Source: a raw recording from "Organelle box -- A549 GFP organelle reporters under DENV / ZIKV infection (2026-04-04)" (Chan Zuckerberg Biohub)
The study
Live A549 human lung adenocarcinoma cells, each well carrying one GFP-tagged organelle marker, were imaged in 3D every 6 h on a spinning-disk confocal under three conditions: uninfected, dengue virus or Zika virus. For this marker there is one well per condition, with 9 fields each.

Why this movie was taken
It is one field of the dengue well (C5) in a systematic collection, not chosen for what it shows. Left panel: GFP-tagged RPL36, a ribosome marker, as the archive's maximum projection, which may not span the whole cell depth; gamma 0.7, fixed contrast, brightest parts can saturate. Right panel: label-free phase of the same field, one plane, reconstructed from brightfield. Scale 0.352 µm per pixel. Five frames, at 0, 6, 12, 18 and 24 h after the first; filming began a few hours after virus was added, exact delay and dose not given. No channel reports which cells are infected. Cells can move, divide or detach unseen between frames. Bleaching, drift and focus are uncorrected. Fields of one well may overlap and are not independent replicates.

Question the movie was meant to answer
Do the distribution or brightness of the RPL36 signal, or the shape and number of the cells, change over 24 h in the dengue-exposed well, and does any change differ from the uninfected and Zika wells?

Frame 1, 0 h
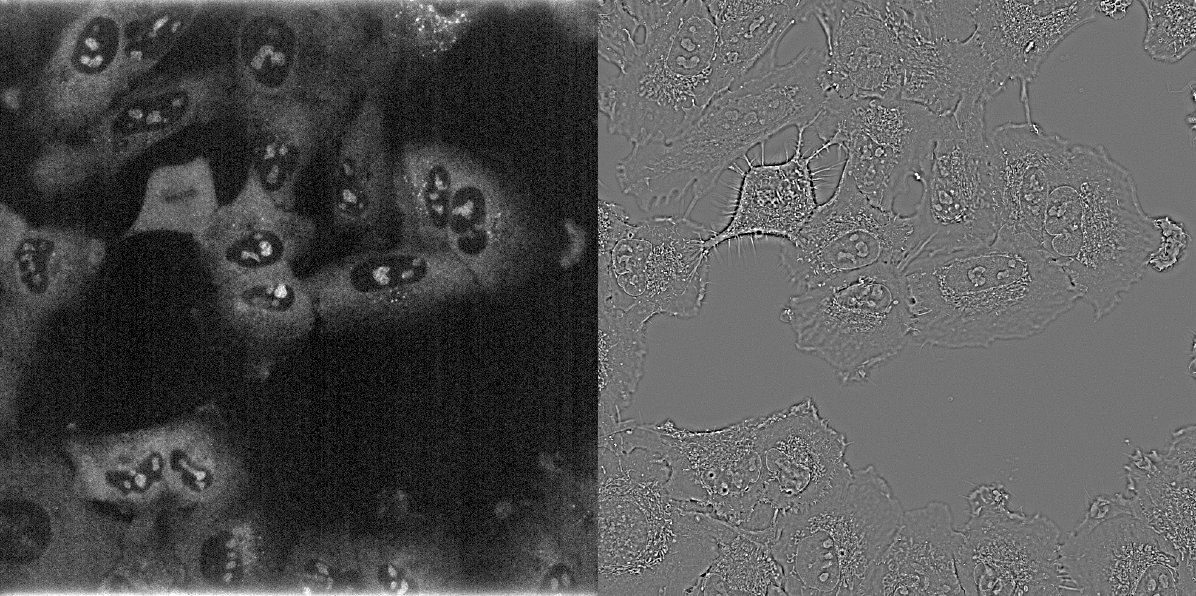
A549 cells make ribosomes in two places, and GFP-RPL36, a protein of the large subunit, reports both. Ribosomal proteins are made in the cytoplasm and imported into nucleoli, where they join new rRNA; the subunits are then exported to translate. Accordingly, interphase cells here show bright, often multiple nucleoli in a dark nucleoplasm, surrounded by a diffuse cytoplasmic pool too dense to resolve into single ribosomes. Nucleolar brightness shows where the protein concentrates, not how fast ribosomes are made.

Dengue brings no ribosomes of its own: its RNA genome is translated into a polyprotein by host ribosomes at the ER. The experiment asks whether infection alters this ribosome pool, the nucleoli or cell survival.

A few hours after virus addition, the cells look healthy: spread, with thin lamellae, in a patchy sheet with open gaps. One is dividing. It has drawn in its edges, leaving retraction fibres, its nucleoli have dispersed, and RPL36 fills the cell except for a dark bar, the chromosomes aligned at metaphase. So at least this cell is still cycling. Some cells hold bright cytoplasmic puncta, perhaps lysosomal or autofluorescent. Nothing shows which cells, if any, are infected.

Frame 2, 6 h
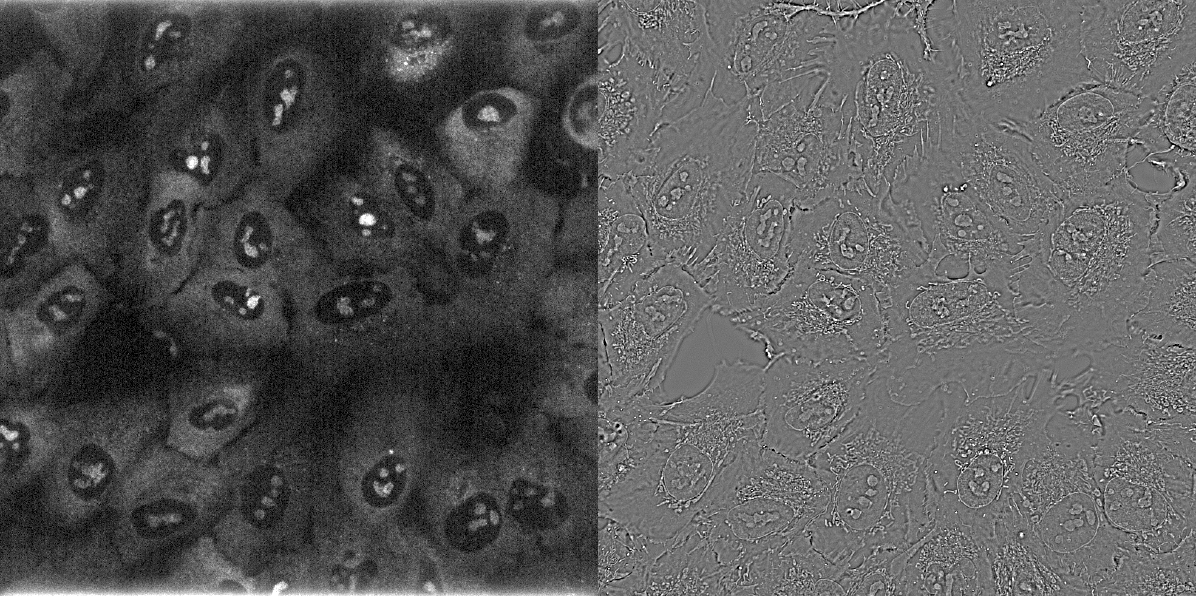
The A549 cells have spread and crawled into the open space, turning the patchy sheet into an almost continuous one with one clear gap left. More nuclei now lie in the field, several where there were no cells at 0 h. Migration from outside probably supplied most of them, with some division. The metaphase cell has gone; interphase cells occupy its place and may include its daughters, but six hours is too long to trace them.

Cytoplasmic RPL36 is dimmer in many spread cells, including the one with the long nucleus and its lobed-nucleus neighbour, while a compact cell near the upper right edge stays bright. Thinner cytoplasm probably explains much of this; bleaching, focus or real ribosome loss are not excluded. Nucleoli remain distinct. One is now intensely bright, but others have dimmed, so there is no shared nucleolar response. The sheet's growth argues against widespread cell death so far, but does not show that dengue failed to enter.

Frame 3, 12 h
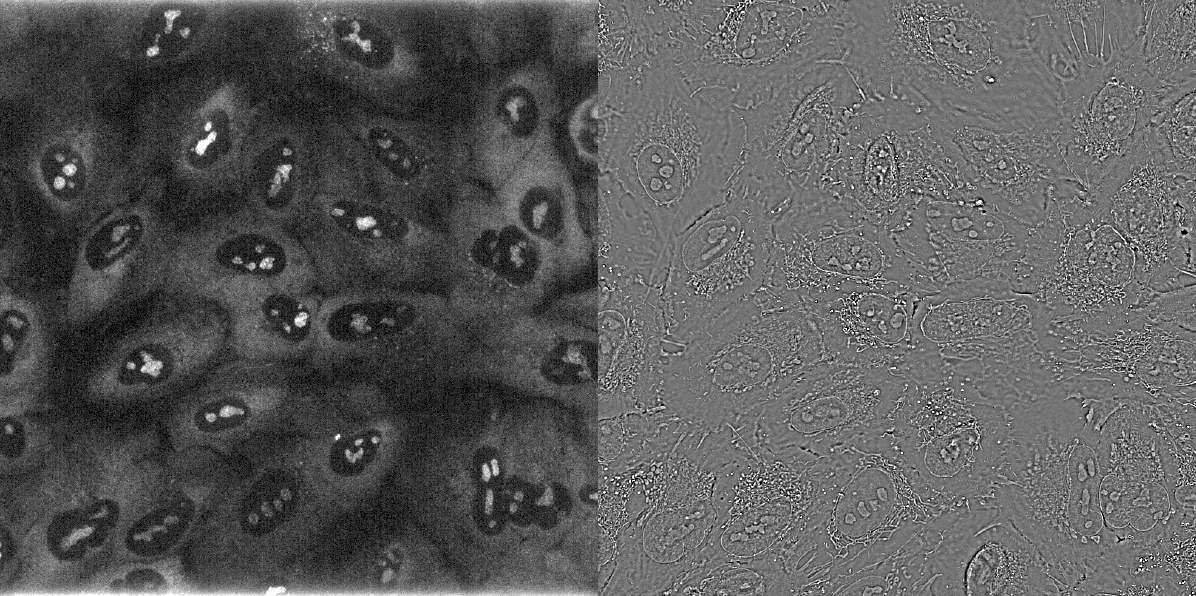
The A549 cells have closed their last clear gap: a spread cell with strongly labelled nucleoli now lies where there was bare substrate, so the sheet is essentially continuous. It most likely crawled in from the edge, though 6 h hides the route. The cells remain adherent and motile, with no visible wave of rounding or loss.

Several cells can still be recognised, including the long-nucleus cell and its neighbour. The cell below the former gap has kept its place, but its nucleoli have gone from dim to bright, while the exceptionally bright nucleolus seen at 6 h has faded somewhat. RPL36 therefore shifts cell by cell, perhaps with cell-cycle stage, subunit assembly or focus, rather than in one common response. Nucleoli keep varied, lobed shapes, without general dispersal.

Cytoplasmic RPL36 stays diffuse and uneven, with no obvious ER-like clustering. Viral translation could be under way without visibly redistributing this abundant pool. Lower right, crowded, lobed nuclear profiles may be overlapping or multinucleate cells; they do not identify infection.

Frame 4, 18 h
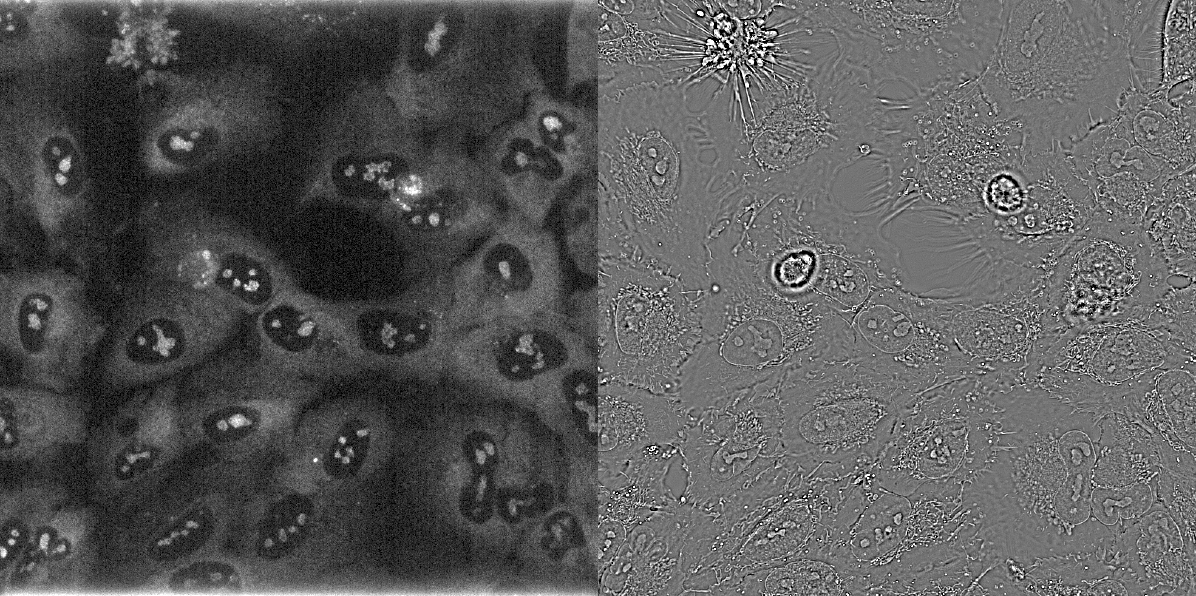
At least one A549 cell appears to be dying, and the sheet has reopened. At the upper left edge, a cell has collapsed into a cluster of blebs, leaving radiating retraction fibres. Its RPL36 is in granular clumps, with no recognisable nucleus or nucleoli. A mitotic cell would be smoother, so apoptosis is more likely. Two compact, refractile bodies with clumped RPL36 lie on or against spread cells. They are probably apoptotic fragments or shrunken cells, perhaps being engulfed.

A new gap has opened between the four-nucleolus cell and the long-nucleus cell, on ground covered at 12 h by the cell with the exceptionally bright nucleolus and a neighbour. They may have died or moved away; one refractile body lies just beyond the gap, and fibres at its margin suggest pulled-back edges. The cell that closed the earlier gap survives, recognisable by its star-shaped nucleolus.

The survivors show no matching ribosome response: that star-shaped nucleolus is dimmer but keeps its form, the bright nucleoli of the cell below it stay bright, and cytoplasmic RPL36 stays diffuse. Dengue can trigger apoptosis, yet fully infected A549 cultures showed no obvious change in form at 28 h in other work [PMC3966871]. Light damage or background death could also do this, so the cause is open.

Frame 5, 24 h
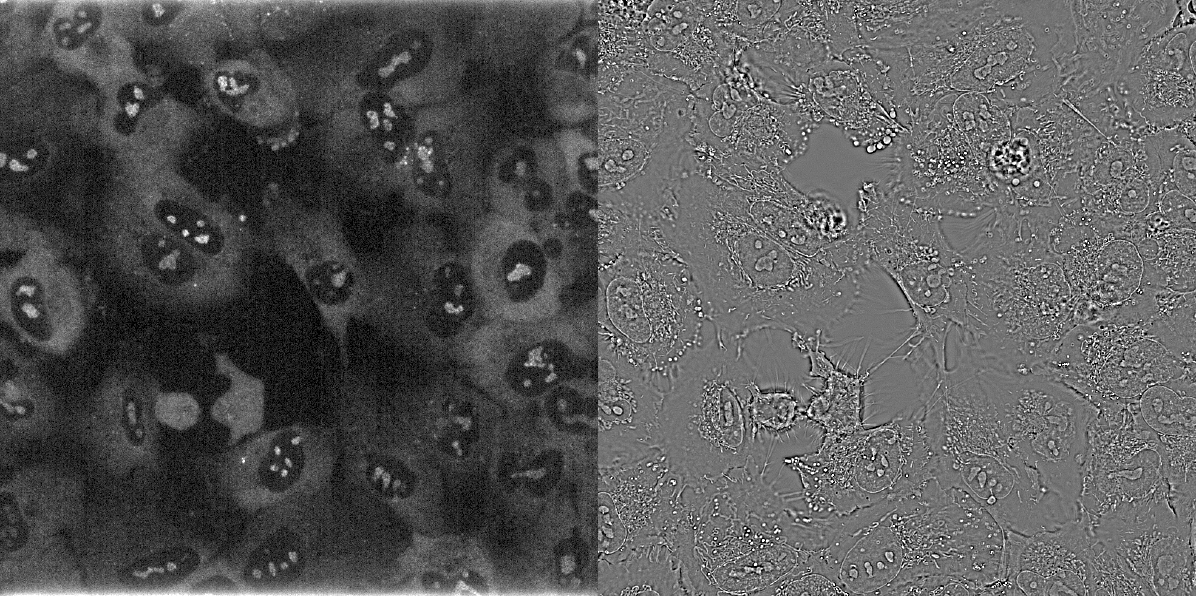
The A549 sheet is still rearranging rather than collapsing. Cells have grown back over most of the 18 h gap, while others have opened. The two-nucleolus cell, probably recognisable by its nucleoli, has moved into the old gap and tapers into a tail along the edge of the largest new one. That new gap surrounds two small neighbouring cells filled with smooth RPL36, without clear nuclei or nucleoli. Retraction fibres and a narrow apparent link suggest sisters finishing division. They lie where the cell with bright nucleoli below the star-nucleolus cell was at 18 h, and it is no longer recognisable, so it was probably their mother. Its rounding would have pulled its edges in and bared the substrate, so this gap need not mean death.

Another cell carries RPL36-containing blebs along its free edge, perhaps from retraction or injury. The blebbed corpse is no longer recognisable, detached or cleared. Two refractile bodies still lie against cells. Both hold less RPL36, and one has lost most of its clumps, consistent with leakage or digestion after engulfment.

The star-shaped nucleolus is dimmer and more compact, while the adjacent nucleus keeps four bright ones. By 24 h, ribosome changes remain cell-specific, with no common nucleolar breakdown or cytoplasmic clustering. Infection may still be present; this field alone cannot attribute the losses to dengue.

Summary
A549 cells concentrate RPL36 in nucleoli, where large ribosomal subunits are built, and hold a diffuse pool in the cytoplasm, where ribosomes translate host and, if infected, dengue RNA. At 0 h a patchy sheet of healthy-looking cells includes one in metaphase, with RPL36 spread through the cell but excluded from the chromosomes. Spreading and probable immigration nearly fill the field by 6 h and close it by 12 h, while cytoplasmic RPL36 dims by 6 h in several flattened cells, without falling further. At 18 h one cell has collapsed into blebs, two refractile bodies lie on or against other cells, and a new gap has opened beside the four-nucleolus cell. The cell that closed the earlier gap, with its star-shaped nucleolus, survives. By 24 h the blebbed cell is no longer recognisable and most of that gap is covered again. The largest new gap surrounds two small cells with diffuse RPL36 that are probably finishing division. Interphase nucleoli remain distinct throughout, differing from cell to cell.

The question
This movie answers the question partly. Within the field, bare substrate falls from about a quarter of the area at 0 h to almost none at 12 h. Then a few cells probably die and gaps reopen (18 and 24 h); field counts cannot separate division, migration and loss. RPL36 keeps its nucleolar and diffuse cytoplasmic distribution in all five frames. Its brightness varies between cells. The slight cytoplasmic dimming by 6 h does not progress, which fits flattening or focus better than steady bleaching or ribosome loss, and two uninfected fields dim slightly too. No shared nucleolar breakdown or cytoplasmic clustering is visible, although subtle changes could be missed.

This movie alone cannot say whether anything differs from the uninfected or Zika wells, and infected cells are unmarked. Companion fields give a hint. Two uninfected fields show no refractile bodies or collapsed cells over 24 h, whereas a second dengue field and two Zika fields do, with four to six such objects each by 24 h. The late deaths may therefore be linked to virus exposure, but they are not specific to dengue, and one well per condition cannot exclude a well effect.

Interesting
1. Neighbours may be clearing dying cells. Two refractile bodies at 18 h apparently persist at 24 h, both with less RPL36 and one with almost none. This could be digestion after engulfment, or leakage or a change of focus. Airway epithelial cells can ingest apoptotic cells [PMC7448217]. Confidence is low to moderate. Test with frequent 3D imaging, a membrane dye and a pH-sensitive label.

2. Some cells carry lobed or closely paired nuclei, clearest lower right at 12 and 18 h. Failed cytokinesis or cell fusion could produce them, as could overlapping cells. Uninfected fields contain similar nuclei, so they are not a sign of dengue. The shapes are clear, the cause is not. Test with DNA and membrane labels, tracking divisions and comparing frequencies between wells.

3. Nucleoli change individually: the exceptionally bright one at 6 h looks fainter at 12 h, while others brighten. Cell-cycle stage or subunit assembly could differ between cells. I am fairly sure of the heterogeneity, unsure of its cause. Test with a cell-cycle reporter, nascent-rRNA labelling and viral antigen staining in the same cells.

